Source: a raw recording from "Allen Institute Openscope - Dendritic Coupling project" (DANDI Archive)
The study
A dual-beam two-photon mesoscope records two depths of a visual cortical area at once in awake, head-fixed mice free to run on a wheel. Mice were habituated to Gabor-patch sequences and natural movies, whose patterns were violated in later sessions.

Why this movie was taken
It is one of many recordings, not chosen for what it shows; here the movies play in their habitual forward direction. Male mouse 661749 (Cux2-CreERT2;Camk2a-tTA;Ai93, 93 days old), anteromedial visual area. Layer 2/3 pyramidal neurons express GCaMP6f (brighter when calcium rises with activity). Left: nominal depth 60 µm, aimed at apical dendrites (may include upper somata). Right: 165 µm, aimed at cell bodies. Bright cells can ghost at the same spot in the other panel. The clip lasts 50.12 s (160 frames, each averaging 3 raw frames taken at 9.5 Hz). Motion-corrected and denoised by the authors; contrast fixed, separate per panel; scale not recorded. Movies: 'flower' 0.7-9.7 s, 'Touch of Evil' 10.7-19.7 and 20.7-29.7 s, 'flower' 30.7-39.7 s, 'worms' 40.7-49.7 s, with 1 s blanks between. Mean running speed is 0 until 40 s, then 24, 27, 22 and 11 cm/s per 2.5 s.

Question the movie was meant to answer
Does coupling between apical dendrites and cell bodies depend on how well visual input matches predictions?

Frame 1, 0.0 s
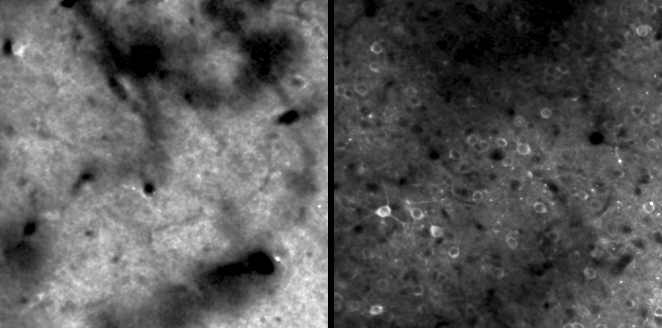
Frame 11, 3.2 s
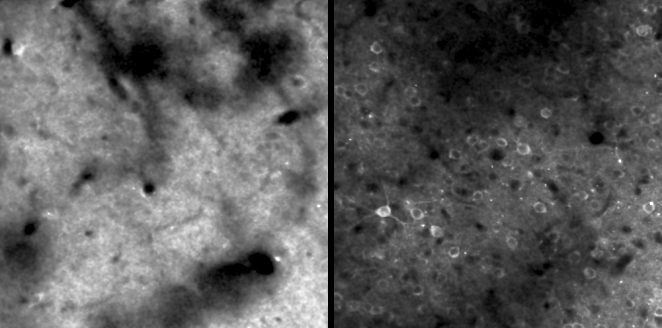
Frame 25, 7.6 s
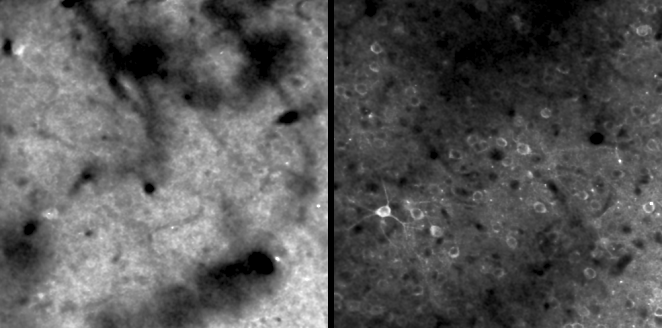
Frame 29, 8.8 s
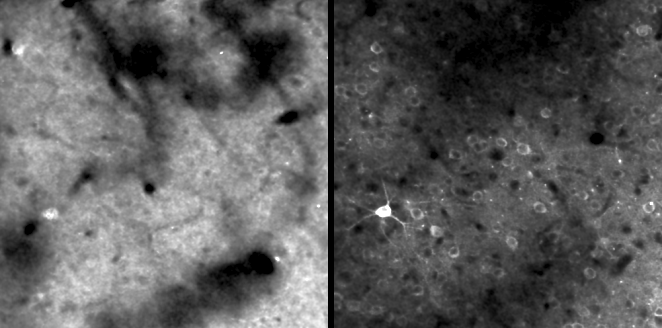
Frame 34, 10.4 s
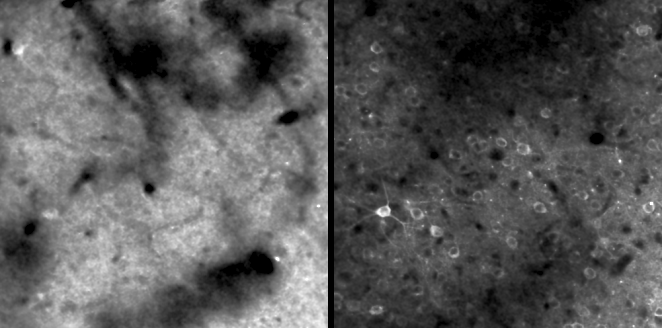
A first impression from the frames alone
One layer 2/3 neuron fires after every movie end, and its brightness in frame 1 may be a sixth offset response. Seen: this cell brightens within about 0.3 s of all five movie ends (9.8, 19.9, 29.9, 40.0, 49.8 s), after three different clips, standing and running. It is also bright at 0.0 s and back to baseline by 0.6 s. Inference: with 9 s clips and 1 s blanks, 0.0 s falls about 0.3 s after the end of any preceding clip, which is where its offset responses peak, so the record may hold six of six. It also fires at 12.9 s, so it is not purely an off cell. Known: luminance-off responses are common in visual cortex. What is unusual is one cell marking the end of unrelated clips in a higher visual area; it could signal luminance change, loss of contrast or motion, or the end of a learned sequence.

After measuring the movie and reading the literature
One neuron fires whenever a movie ends
In one 50-second recording from a mouse visual area, 1 of 103 active spots lit up at all five movie endings, most simply because that nerve cell responds when the picture gives way to a blank screen, although the cause is untested and it also fired twice in mid-movie.

One layer 2/3 neuron in a mouse's anteromedial cortex brightened at 5 of 5 movie ends in this excerpt and at 0 of 5 starts. What causes it is untested: gaze, pupil, screen luminance and the rest of the session are not available.

With the display gamma undone, the peaks were 77, 88, 30, 37 and 83% above baseline, against about 1% noise; the last is cut off by the end of the clip. The signal fills one soma in the deep plane. Its surround and the shallow plane stay nearly flat, and residual motion is at most 0.15 px. Averaging three raw frames blurs the timing to 0.3 s and denoising may smear the small rise before the first end, but they would not create these transients.

It is not a pure end detector. It also fired in mid-movie at 12.9 and 43.5 s, so 5 of 7 transients follow an end, and the 12.9 s event did not recur when that clip played again.

It is the only one of 103 active spots to reach 5 of 5; the other 102 reach 0 or 1 at the same threshold. This holds for thresholds from 5 to 40%; at 50% it reaches 4 of 5. Independent chance predicts 0.0008 such cells, 0.008 over ten phases. Across 691 spots and nine phases of five recordings, 4 of 5 occurs six times and 5 of 5 only here. No spot in four other recordings reaches 3 of 5 ends at the 10% threshold.

Repetition was not shown. In the same mouse on day 120 the mapped spot was silent at the ends; on day 85 a structure there fired about 2 s before 3 of 5 ends, not after them. Identity is uncertain, but this does not help the claim.

I favour an OFF response to picture giving way to blank (75%). Peaks differ two- to three-fold between ends of the same clip, so a fixed luminance step is not the whole account. Gaze or arousal, coincidence and a learned end signal remain possible; the last is not favoured because end and blank always coincide.

Frame 1 shows a decaying transient (55, 19, 6%) compatible with an end at about -0.3 s, but no earlier stimulus time is given, so I count five, not six.

The record reports none of this and I found no paper for the dataset. The nearest paper opened, PMC10192216, describes average transients at stimulus offset in a sister dataset; PMC12094227 describes interval-active units in visual cortex. What is left is one clean example in AM, not a new kind.

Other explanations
1. Eye movement, pupil or arousal at the blank, about 11%. For: variable amplitude; running begins about 40 s. Against: 3 of 5 ends were at rest, and no other spot follows them all. Untestable here.
2. Learned end-of-sequence or timing signal, about 5%. For: three different familiar clips. Against: end and blank coincide 5 of 5 times, so nothing separates them; no consistent anticipation.
3. Coincidence in a search, about 8%. For: 6 of 6,219 spot-phases reach 4/5 and only five trials exist. Against: expected 5/5 cells 0.0008 to 0.008; holds at thresholds 0.05 to 0.4; 0 of 5 starts.
4. Artefact of motion, ghosting, display or light leak, about 1%. Against: flat surround and left panel, motion at most 0.15 px.

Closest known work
Nearest: PMC10192216 (opened at passages). Same: pyramidal somata and dendrites of mouse visual cortex, transients when stimuli give way to gray. Differs: ROI averages, Gabors and visual flow, not a single AM cell with natural movies.
PMC12094227 (opened at passages): visual-cortex clusters suppressed during images and active in the interval; explains omission responses by OFF responses and possibly temporal expectation. Differs: flashed images in a task, spikes.
PMC10619982 (opened at passages): movie-tuned neurons including AM-PM; no end-of-movie cells in the passages read.
PMC8397750 (opened at passages; a check returned only methods; sparse episodes are from its abstract): V1 and natural movies; no offset analysis seen.
PMC11933010 (word search only, no match). PMC9072422 (abstract only): ON/OFF domains in V1.
Left as new: one example in AM with three natural clips; nothing new in kind.

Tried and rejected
- Same-cell test in the same mouse: fields overlap (shifts about -28, -3 px at day 85; -18, -11 px at day 120) but nominal depths differ by 10 and 2 µm. Day 120: the mapped spot has no transient at 5 ends. Day 85: a small elongated structure fires at 17.7, 27.7 and 37.8 s, about 2 s before 3 of 5 ends, with smaller events at 7.9 and 19.5 s and none at offsets. Taken at face value this counts against a stable offset cell; identity is too uncertain to decide.
- Other phases of the cycle give 4/5 in 6 spot-phases, including pre-end firing in day 85 (2 cells at 4 of 5), so 4/5 would not have been notable.
- My onset detector gave 4/5, because it dated the first event to its pre-rise at 9.1 s. The rise score, which ignores that, gives 5/5. The random-time test of a check is not relied on.
- Checks had script errors; the event times printed in a check were discarded.
- No apical counterpart seen at this site; no apical claim is made.
- Averaging and processing: averaging 3 raw frames limits timing to 0.3 s, and the authors' denoising could smear a small pre-rise, but neither would create 30-88% soma-shaped rises at five ends. Excerpting does limit it: 5 trials, a cut last peak and an unseen start.

